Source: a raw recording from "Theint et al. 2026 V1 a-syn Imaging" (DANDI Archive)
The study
Lewy body dementias involve alpha-synuclein aggregates in cortical neurons and impaired visual perception. The authors inject primary visual cortex (V1) of Thy1-jRGECO1a mice with alpha-synuclein pre-formed fibrils, which seed aggregates, or a control solution, and image the awake mice through a cranial window over the following months.

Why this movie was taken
It is one of many recordings made to compare spontaneous and visually evoked activity. Here the head-fixed mouse faces a black screen, with no grating stimulus, 5 months after injection; the file does not say which injection it received. Two-photon imaging, 200 µm deep. Left: jRGECO1a fluorescence, brighter when neurons and their processes fire; it does not report aggregates. Right: dF/F in the same field, against each pixel's 30th percentile in this clip, black 0% to white +84%; faint flickering grain is photon noise. Pixels 1.1 µm. The clip is a 59.6 s excerpt (150 frames, 0.4 s apart, each averaging 4 raw frames taken at 10 Hz), so fast events are blurred. Frames were rigidly aligned and smoothed; motion in depth remains and bleaching is uncorrected. No structures are labelled. The picture may be rotated or mirrored, and the clip may be uneventful.

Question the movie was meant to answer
Without a visual stimulus, does calcium signal in this field change, and if so where, when and how strongly?

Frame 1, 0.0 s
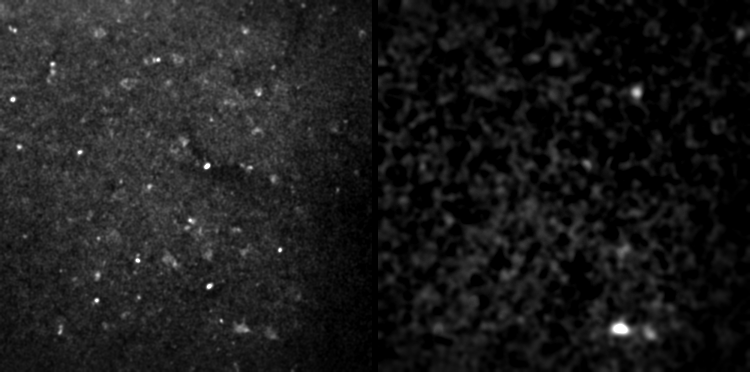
This is mouse primary visual cortex at a depth that is probably layer 2/3, where pyramidal neurons exchange excitation through dendrites and axons while local inhibition keeps most of them quiet. Spikes open voltage-gated calcium channels, and the calcium that enters makes jRGECO1a brighter. The indicator decays more slowly than a spike, so each transient stands for one spike or a burst. Without a grating, firing in awake V1 is driven by ongoing recurrent, thalamic and arousal-related input. The recording asks how much such activity this circuit produces 5 months after injection; aggregates are invisible here, and the injection is unknown.

At the start, activity is sparse. Faint cell bodies, some ring-like as expected when the nucleus excludes indicator, lie in a haze of neuropil. One soma low in the field is strongly active, near the top of the dF/F range, with a weaker neighbour beside it; another cell in the upper part is moderately active. These were probably firing at or just before the clip's start. Most other somata sit near baseline. The brightest compact spots mostly lack matching dF/F, so they are probably stable indicator accumulations or autofluorescent lipofuscin rather than firing cells. The dark streak near the centre is probably a blood vessel, which lacks indicator.

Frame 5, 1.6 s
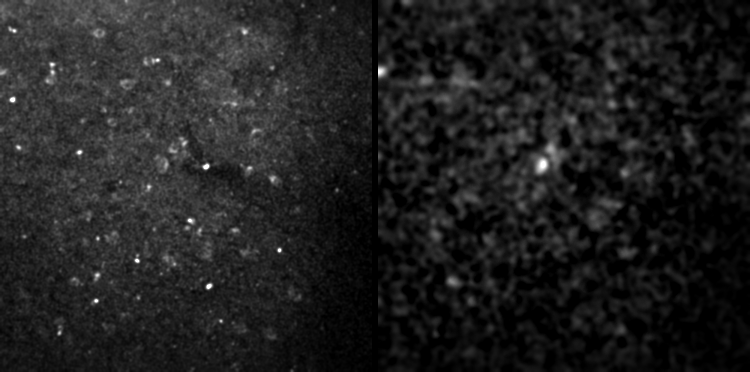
The circuit passes activity from one small set of cells to another. The strongly active soma low in the field dims by 0.4 s and is back near baseline by 0.8 s, as is its neighbour, as expected when calcium is pumped out and jRGECO1a releases it after firing stops. In V1 of anaesthetised mice from these transgenic lines, the signal halves within about 0.11–0.18 s of firing (PMC6181368), so a burst can disappear in one or two frames here. After a quiet moment at 0.8 s, two somata flanking the vessel brighten at 1.2 s. One fades by 1.6 s while the other strengthens, with a weaker neighbour beside it.

Neuropil also rises by about 7% across the field at 1.2 s and is slightly lower at 1.6 s, possibly from shared synaptic or arousal-related input. The first cells nearly vanish from the raw image, but the deposits and the fixed texture of the tissue stay the same throughout. Brain movement in depth is therefore an unlikely cause of this turnover, and spiking in different cells the better one.

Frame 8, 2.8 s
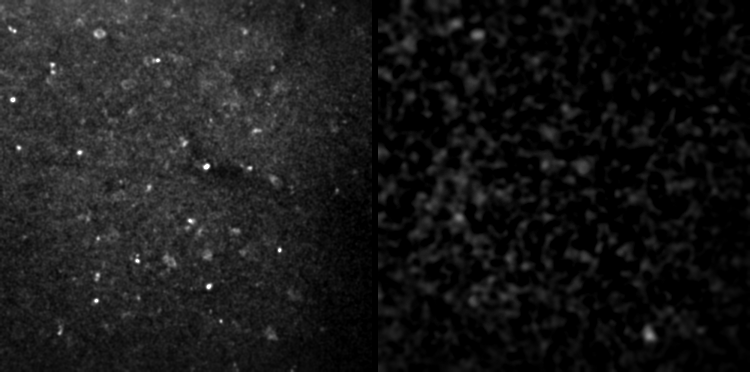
The field falls back to a near-baseline state, with only isolated weak activity by the end. The soma beside the vessel that dominated at 1.6 s has lost most of its signal by 2.0 s and is at baseline by 2.4 s, as is its weaker neighbour, and the faint neuropil rise subsides over the same steps. So quick a loss fits the fast decay of jRGECO1a in these mice: firing probably stopped near 1.6 s and calcium was cleared before the next frame was complete. The deposits and the fixed texture of the tissue stay unchanged, so the cell need not have left the focal plane.

At 2.8 s, two widely separated somata, one near the upper edge and one near the lower edge, become weakly to moderately brighter in both signals. They are probably firing sparsely and independently, although each has only this one frame of clear support. Nothing indicates a population-wide event.

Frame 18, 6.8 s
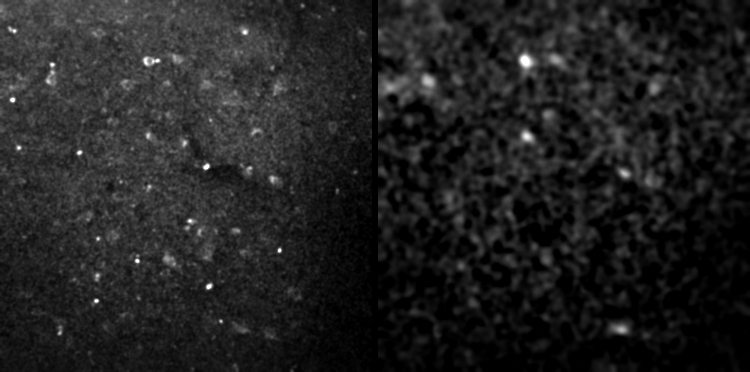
The circuit moves from near silence into scattered, asynchronous activity, with different small sets of somata rising in turn. The two cells that brightened at 2.8 s are back near baseline by 3.6 s, when one ring-like soma in the upper field becomes strongly active. It peaks at 4.0 s, is near baseline at 4.8 s and returns more weakly at 5.6 s, probably reflecting separate spike bursts. Another ring-like soma close to it, faint until then, is the brightest cell at 6.8 s, as several other upper-field somata and one beside the vessel also rise.

Low in the field, two adjacent somata brighten together by 4.8 s. One peaks at 5.2 s and fades by 6.0 s. The other, the same soma that was strongly active at 0.0 s, peaks at 5.6 s and remains elevated at 6.8 s, so this neuron has fired again. Neuropil holds about 5–7% above baseline from 4.8 to 6.8 s and is strongest in the upper field at the end, where most of the active somata lie. Shared local or arousal-related input is a likely cause, since the deposits stay round and the tissue texture does not change.

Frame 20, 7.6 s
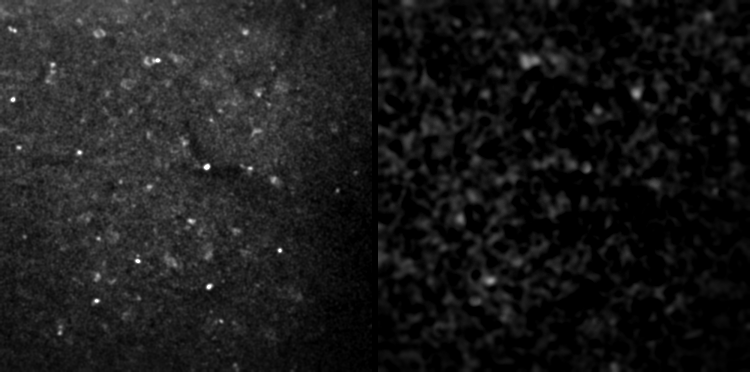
The circuit drops back toward quiet, with only one soma showing a graded decline. The ring-like upper-field cell that dominated at 6.8 s is dimmer but still clear at 7.2 s and at about half its peak by 7.6 s. This is slower than jRGECO1a's own decay in these mice, so the cell probably went on firing at a falling rate, or took longer to clear the calcium of a strong burst. By 7.6 s its dF/F patch spreads onto the adjacent compact spot, and the deposits as a group dim slightly, so a small movement begins to contribute there.

Most other cells bright at 6.8 s, including the one beside the vessel and the one low in the field, are near baseline by 7.2 s, and the neuropil falls too. The tissue texture hardly changes across that step, so brief firing that ended near 6.8 s explains the joint loss better than a depth shift does. Two other cells are weakly elevated at 7.6 s, with too little support to call them firing.

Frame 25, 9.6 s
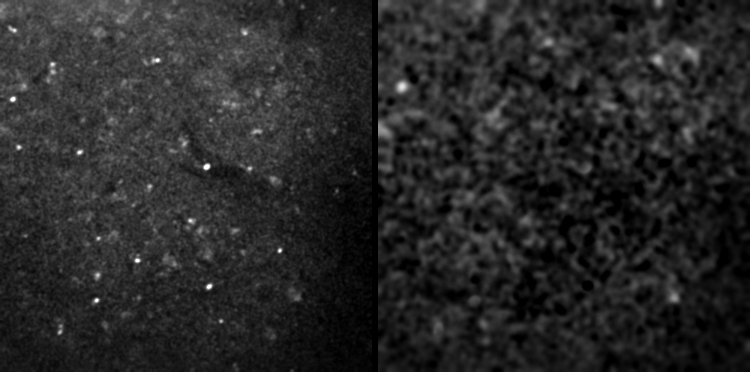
The circuit moves from brief, isolated somatic signals to a weak rise spread across the neuropil. At 8.0 s two separate upper-field somata brighten strongly in dF/F and are also brighter in the raw signal; one is the ring-like cell near the upper edge. Both are close to baseline by 8.4 s, which fits brief firing and the fast decay of jRGECO1a in these mice, while the rest of the field stays quiet.

From 9.2 s, and more strongly at 9.6 s, the neuropil brightens across the whole field, by about 11%. This could be calcium entering many dendrites and axons during shared recurrent or arousal-related input. The compact deposits, however, lose about 15% of their brightness at 8.8–9.2 s and the fixed texture of the tissue begins to change, so the brain is shifting at the same time; the two can coincide when an awake mouse moves. The deposits are recovering as the neuropil peaks, so movement alone does not account for the rise. A left-side signal becomes bright at 9.6 s, where a weaker one was seen at 4.8–5.2 s, with weaker patches on the opposite side that have only one frame of clear support.

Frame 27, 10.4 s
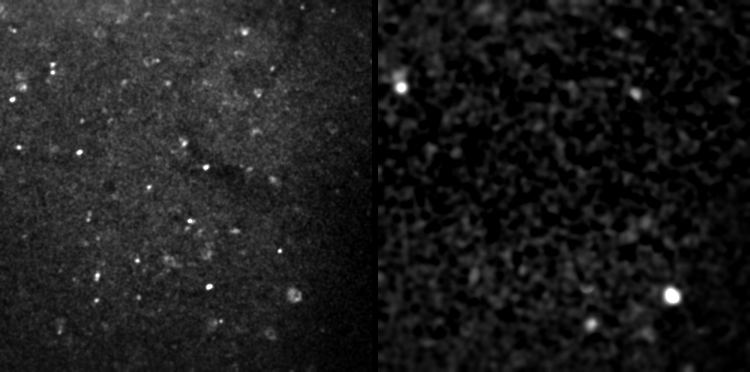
The circuit concentrates its activity into a few separate cells as the neuropil rise fades, largely gone by 10.4 s. The clearest is a ring-like soma low in the field, on the side opposite the left-hand cell: weak at 9.6 s, moderate at 10.0 s and near the top of the dF/F range at 10.4 s, with its cytoplasm clearly brighter around a dark nucleus. This stepwise climb probably reflects continued spiking, with calcium entering faster than it is cleared. A second, weaker soma low in the field appears at 10.0 s and strengthens; an upper-field ring-like cell has clear support only at 10.4 s.

The left-hand signal persists and strengthens, with a fainter neighbour, so it was not a one-frame flicker. It is compact, however, so my calling it a soma may be wrong. Several compact spots elsewhere dim while others sharpen, which suggests a depth shift that could contribute to all these rises.

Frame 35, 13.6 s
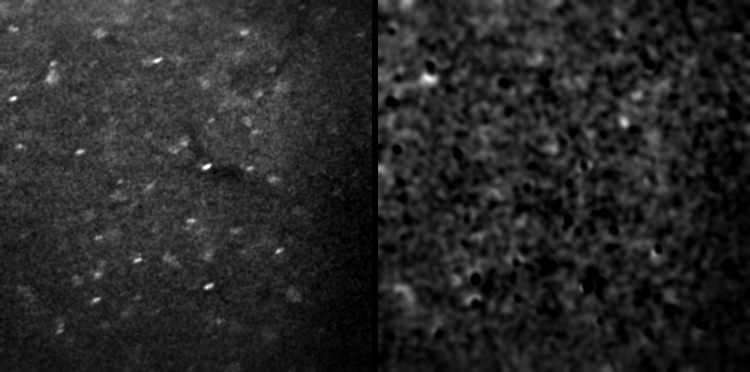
Activity passes between a few individual cells while the brain shifts, until fast movement disrupts the picture at 13.6 s. The ring-like soma low in the field stays at the top of the dF/F range through 10.8 s, falls to a moderate level by 11.6 s and lingers, weaker, through 13.2 s. The tail lasts far longer than jRGECO1a needs to decay, so it needs continued spiking, or a plane that now cuts more of this cell. Meanwhile the upper-field ring-like cell jumps from weak at 11.2 s to near maximum at 11.6 s and stays there through 13.2 s, while a neighbour rises only at 12.0 s. Their separate time courses favour asynchronous firing, but the fixed texture of the tissue is altered from 11.6 s and the deposits blur briefly at 12.8 s, so the long plateau may be partly a change of plane.

At 13.6 s the deposits all stretch in one direction and gain dark dF/F holes, so the tissue moved during the frame. The neuropil rises by about 12% at the same moment and may include arousal- or movement-related input. The left-hand signal dips at 10.8 s, recovers and is nearly gone by 12.0 s, so it was less sustained than I suggested.

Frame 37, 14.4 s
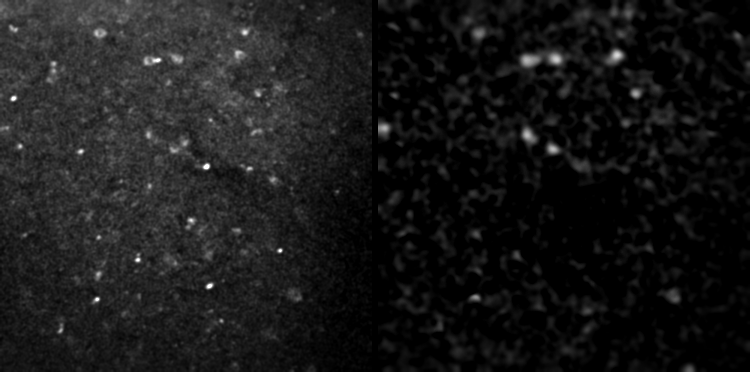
The tissue settles, and a few separate neurons stand out as the neuropil falls back to baseline. The compact deposits are stretched most at 14.0 s and nearly round again by 14.4 s, so the fast movement within frames has stopped. The neuropil rise is already down to about half at 14.0 s, while the smear is at its worst. The rise therefore starts with the movement but does not simply follow its size, which leaves room for a brief synaptic or arousal-related input.

One soma near the vessel's upper end is a candidate for firing: it is bright at 14.0 s and still elevated, though weaker, at 14.4 s, while the deposits change shape around it. A signal at the left edge also spans both frames. At 14.4 s a pair of ring-like upper-field somata, another farther across and a second cell by the vessel become bright. They could be spiking after the movement, but the fixed texture of the tissue is still clearly altered and a thin dF/F band follows the vessel, so the brain has settled at a slightly different plane. This single frame cannot separate the two.

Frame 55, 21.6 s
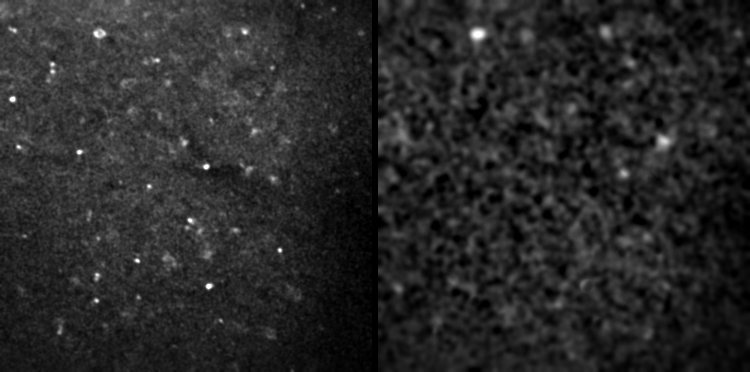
The circuit returns to sparse somatic signals as the tissue comes back to its usual plane, then the neuropil brightens abruptly around an already active neuron. One of the upper-field pair climbs further at 14.8 s and is near baseline by 15.6 s, as expected for a short burst. The upper-field soma still bright at 15.6 s fades by 16.4 s along with the altered tissue texture, so plane may contribute to it. The later cells appear with the texture steady: one above the vessel flashes at 17.6 s, and a soma beside the vessel stays active from 18.8 to 20.0 s, long enough to need repeated spiking.

The neuropil fluctuates between near baseline and about 5% until 21.2 s, then jumps to about 12% over the whole field in one step at 21.6 s. The deposits neither brighten nor blur and the tissue texture holds, so this is probably calcium from shared synaptic or arousal-related input rather than movement. The ring-like cell near the upper edge is already bright at 21.2 s, before this jump, and intense at 21.6 s in both signals, so it is probably firing in its own right.

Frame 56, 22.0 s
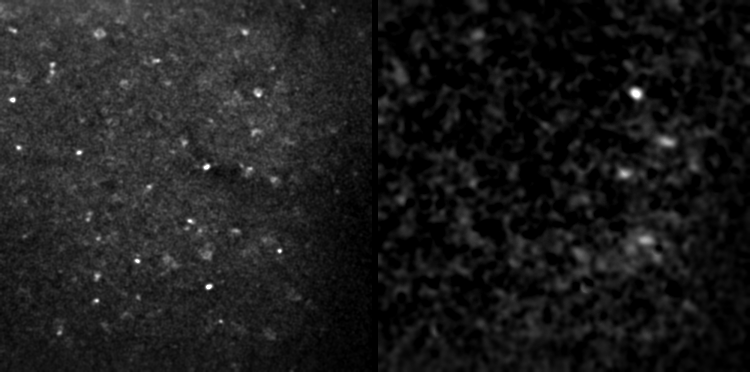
The neuropil rise subsides within one step, while signal continues in a few separate cells. It falls to baseline across the upper field but stays about 7–13% up below and beyond the vessel, so the shared input was brief and ended unevenly. A uniform change of focus would not leave such a patch. The deposits lose a little sharpness, so a small movement may accompany the fall.

The ring-like cell near the upper edge drops from near the top of the dF/F range to weak. A loss this steep is what jRGECO1a's fast decay predicts once a burst ends, so the spike-burst reading stands. Another upper-field soma, on the opposite side, becomes intensely bright in both signals. It was also active at 0.0 s and around 12–13 s, so this neuron is recurrently bright, though the present rise has only one frame of support so far. Two cells near the vessel stay elevated across both frames, making sustained firing plausible there. Below them, a soma brightens within the persisting neuropil patch, possibly reflecting local input.

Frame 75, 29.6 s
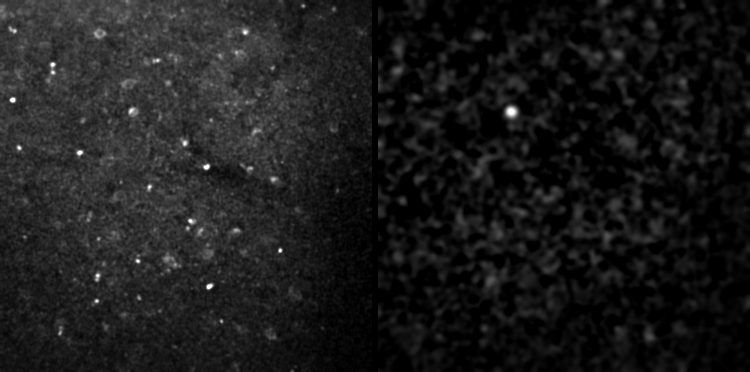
The circuit falls nearly silent, then local groups of cells become active one after another. The ring-like cell near the upper edge flares again at 22.4 s, but all the cells bright at 22.0 s, including the two near the vessel, are near baseline by 23.2 s. The field then stays quiet through 25.6 s.

At 26.0–26.4 s a soma below the vessel brightens inside a patch of raised neuropil about as wide as several cells, and the patch returns more weakly at 28.0–28.4 s. Signal confined to one patch points to local synaptic input and firing there. From 26.4 to 27.6 s one left-side soma is active, strongest at 27.2 s, so it probably fired for about a second. A different upper-field soma rises at 28.4 s, saturates the dF/F range at 28.8–29.2 s and is only slightly dimmer at 29.6 s, although the surrounding neuropil has already begun to fade. So long a plateau needs repeated spiking, because jRGECO1a would otherwise have dimmed. The deposits and tissue texture are steady throughout, so movement explains none of this.

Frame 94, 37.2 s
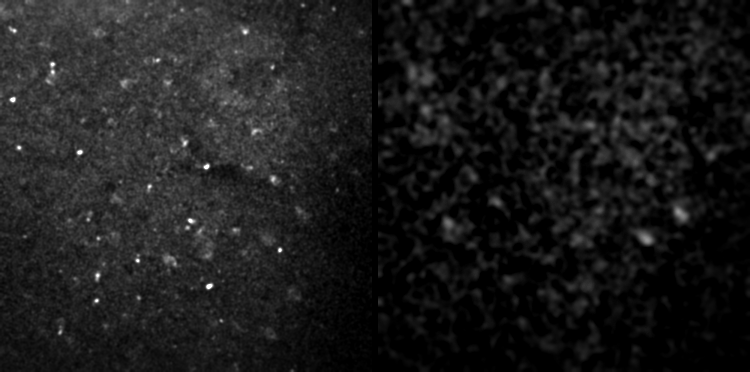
Activity passes among separate cells until the whole circuit falls briefly silent, then the neuropil recovers. The upper-field soma dims at 30.0 s and fires again more weakly at 30.8–31.2 s, as a ring-like soma near the lower edge jumps to the top of the dF/F range in both signals. That cell declines unevenly to about 33.6 s, with returns at 34.4 and 36.0 s. Such a course is far too slow for jRGECO1a to be decaying after one burst, so spiking probably continued. Two cells below the vessel are strong at 31.2–31.6 s and an upper-field cell at 33.2 s.

The main event is field-wide. From 34.8 s the neuropil and nearly all somata dim together, reaching about 13% below baseline at 35.2 s, with no dF/F signal left. The deposits keep their brightness, so the illumination did not fall, and the tissue does not move. Most processes have therefore probably lost their ongoing calcium, perhaps because shared excitatory drive paused. Signal returns first in the lower field on the far side of the vessel by 36.0 s and everywhere at 36.8 s, when neuropil overshoots by about 6% and a soma below the vessel flares. By 37.2 s two neighbouring cells beyond the vessel are moderately active.

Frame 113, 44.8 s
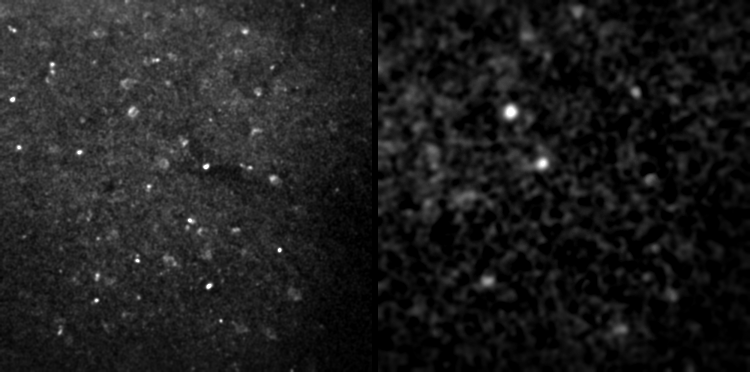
One left-side neuron gives the most repeated signal in an otherwise sparse circuit, until two other cells take over. It is strong from 38.0 to 39.2 s, weak at 39.6 s, strong again from 40.8 to 41.6 s, briefly up at 42.4 s and at baseline by 43.6 s. Successive bursts explain this best. Its dip coincides with a field-wide dimming of the neuropil, but the deposits and tissue texture hold steady, so both probably lost input together rather than moving out of focus. The ring-like soma near the lower edge, active earlier around 31 s, fires again: it peaks at 38.8 s, is weaker by 39.6 s and gone by 40.0 s.

The neuropil recovers patchily from 40.8 s, first in the upper-left field, where one soma flashes at 41.2 s. The upper-field soma on the opposite side is strong at 42.8–43.2 s. At 44.8 s two somata between the upper-left field and the vessel become intensely bright. One is the upper-field soma that dominated at 28.8 s and the other fired at 1.6 s, so both are recurrent. Raised neuropil around them suggests shared local input.

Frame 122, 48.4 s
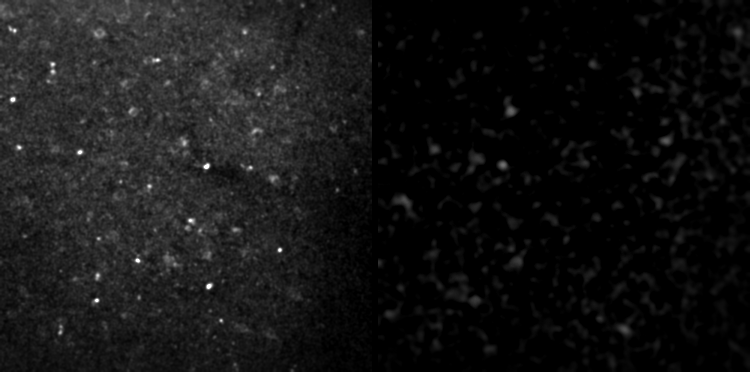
The ring-like cell near the upper edge gives one of the clearest single-neuron transients of the clip, after which the circuit falls almost silent. At baseline through 45.2 s, it is intensely bright in both signals at 45.6 s, dims through 46.4 s, holds a moderate level at 46.8–47.2 s and is near baseline at 47.6 s. The hold outlasts jRGECO1a's decay, so a burst was probably followed by further spikes, and the sharp drop at the end marks where they stopped.

The two somata bright at 44.8 s are still strong at 45.2 s and mostly faded by 45.6 s. At 45.2–45.6 s the soma low in the field that fired at 0.0 and 5.6 s is strongly active again, with its neighbour weakly up. An upper-field soma is active at 46.4–46.8 s, and others near the vessel and in the upper field brighten only briefly.

The neuropil peaks about 6% above baseline at 45.2 s, fades by 46.4 s, recovers at 47.2 s and is about 5% below baseline by 48.4 s. With the deposits and tissue texture steady, fluctuating shared input is the likely cause.

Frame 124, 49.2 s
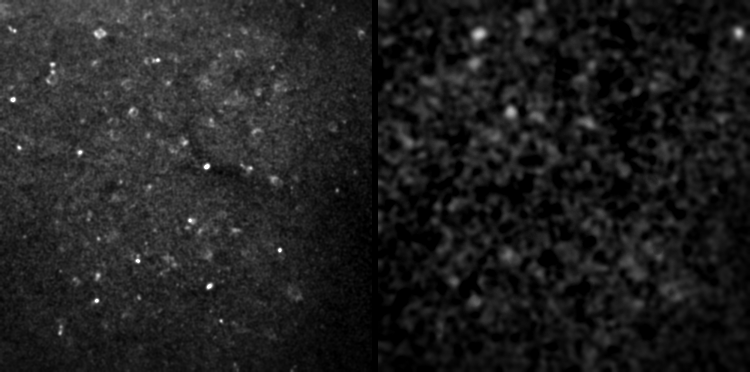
Two separate cells begin to brighten while the circuit is still nearly silent, then a weak, field-wide neuropil rise follows. The ring-like cell near the upper edge, at baseline at 48.4 s, is weakly bright at 48.8 s and clearly active at 49.2 s in both signals. A cell at the far edge of the field climbs over the same frames. Because both start rising while the neuropil is still dark, new spiking is more likely than a field-wide change, and the ring-like cell has probably begun a second burst after its transient at 45.6 s.

The neuropil goes from about 5% below to 6% above baseline in one 0.4 s step at 49.2 s, strongest in the lower field. The deposits keep their shape and brightness, so shared recurrent or arousal-related input is more likely than a depth shift. The upper-field soma that fired at 28.8 and 44.8 s also switches from dark to bright in this step, compatible with a new burst joining the shared input.

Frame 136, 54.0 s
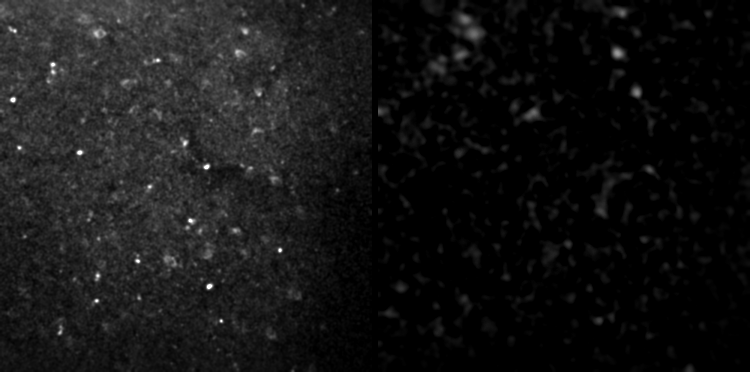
Activity passes from the upper-field cells to a neuron farther across the upper field, then to others low in the field around a second movement of the brain, before the circuit nears silence. The ring-like cell near the upper edge is at its peak at 49.6–50.0 s and stays there as the upper-field neuropil dims, which supports a second spike burst; it is near baseline by 50.8 s. The upper-field soma that switched on at 49.2 s peaks at 49.6 s and is halved by 50.0 s.

The neuron farther across is intensely bright from 50.8 to 52.4 s, starting before the movement, so repeated spiking is likely. At 51.2 s the deposits smear as the tissue moves, and the ring-like soma low in the field that was active at 10–11 s leaps from baseline to the top of the range. It remains strong at 51.6 s, when the smear has gone, then fades through 52.4 s, so firing linked to the movement is plausible, though the plane also resembles that of the earlier episode. A neighbouring low soma peaks at 52.0 s and is gone by 52.4 s. A left-side soma is bright at 53.2 s. By 54.0 s neuropil is about 6% below baseline, with weak upper-field patches left.

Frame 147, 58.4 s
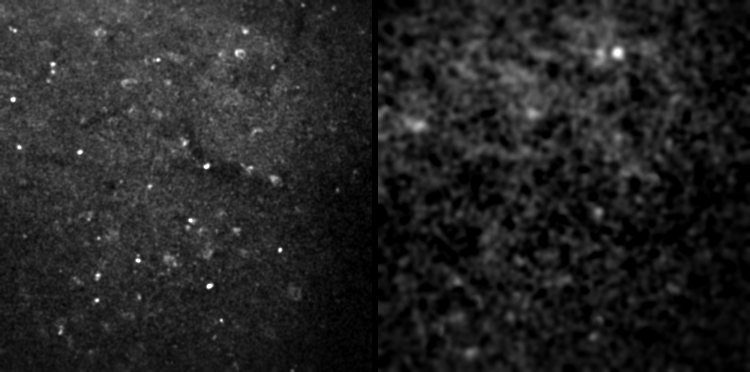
The circuit again hands activity between separate neurons, then ends the interval with a broad neuropil rise. The upper-field patches of 54.0 s are gone by 54.8 s. At 55.6 s the same ring-like cell near the upper edge that fired at 45.6 and 50.0 s becomes intensely bright in both signals, and the neuron farther across returns. Both persist, dimmer, at 56.0 s while the neuropil darkens, so spiking is more likely than a field-wide change. Both are near baseline by 56.8 s.

At 56.8 s a compact signal flashes above the vessel, and several somata below the vessel brighten in a patch of raised neuropil, much where a similar patch appeared at 26 s. Some remain at 57.2 s, so local recurrent input probably engages this group. A weaker signal lies about a cell-width from the first at 57.6 s and may be a neighbour.

By 58.4 s neuropil brightens by about 9%, up to 20% in parts of the upper field, and another ring-like soma there becomes intense. Its patchiness, with deposits and tissue texture unchanged, favours shared synaptic or arousal-related input over movement.

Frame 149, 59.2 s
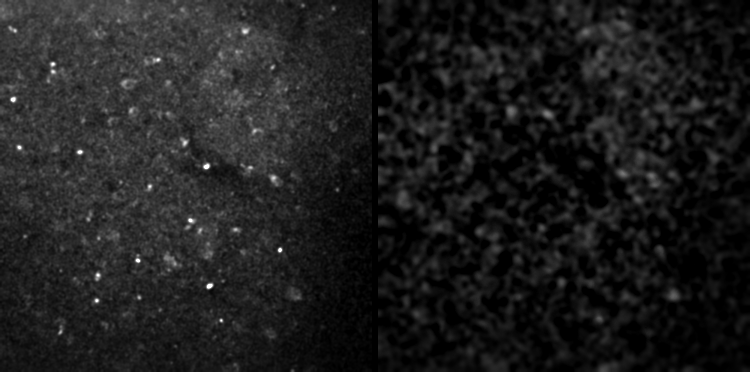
The circuit quiets again as the clip ends. The upper-field ring-like soma that was intense at 58.4 s is down to a diffuse dF/F patch by 58.8 s, and its outline is almost lost by 59.2 s. That pace matches jRGECO1a's fast decay in these mice once firing stops, and the deposits and tissue texture stay the same, so spiking at 58.4 s remains the better reading.

The recurrent upper-field soma to the left of the vessel brightens in both signals at 58.8 s and is weak by 59.2 s, compatible with a brief burst. The neuropil rise persists at about 9% through 58.8 s and has mostly faded by 59.2 s, so the shared input lasted roughly a second.

Across the minute, calcium signal does change without a stimulus: scattered somata rise asynchronously, the strongest saturating the +84% range, over weaker neuropil fluctuations that movement confounds only in limited episodes, chiefly 8–15 s and 51–52 s. No population-wide burst of somata appears, and nothing here shows an effect of the injection.

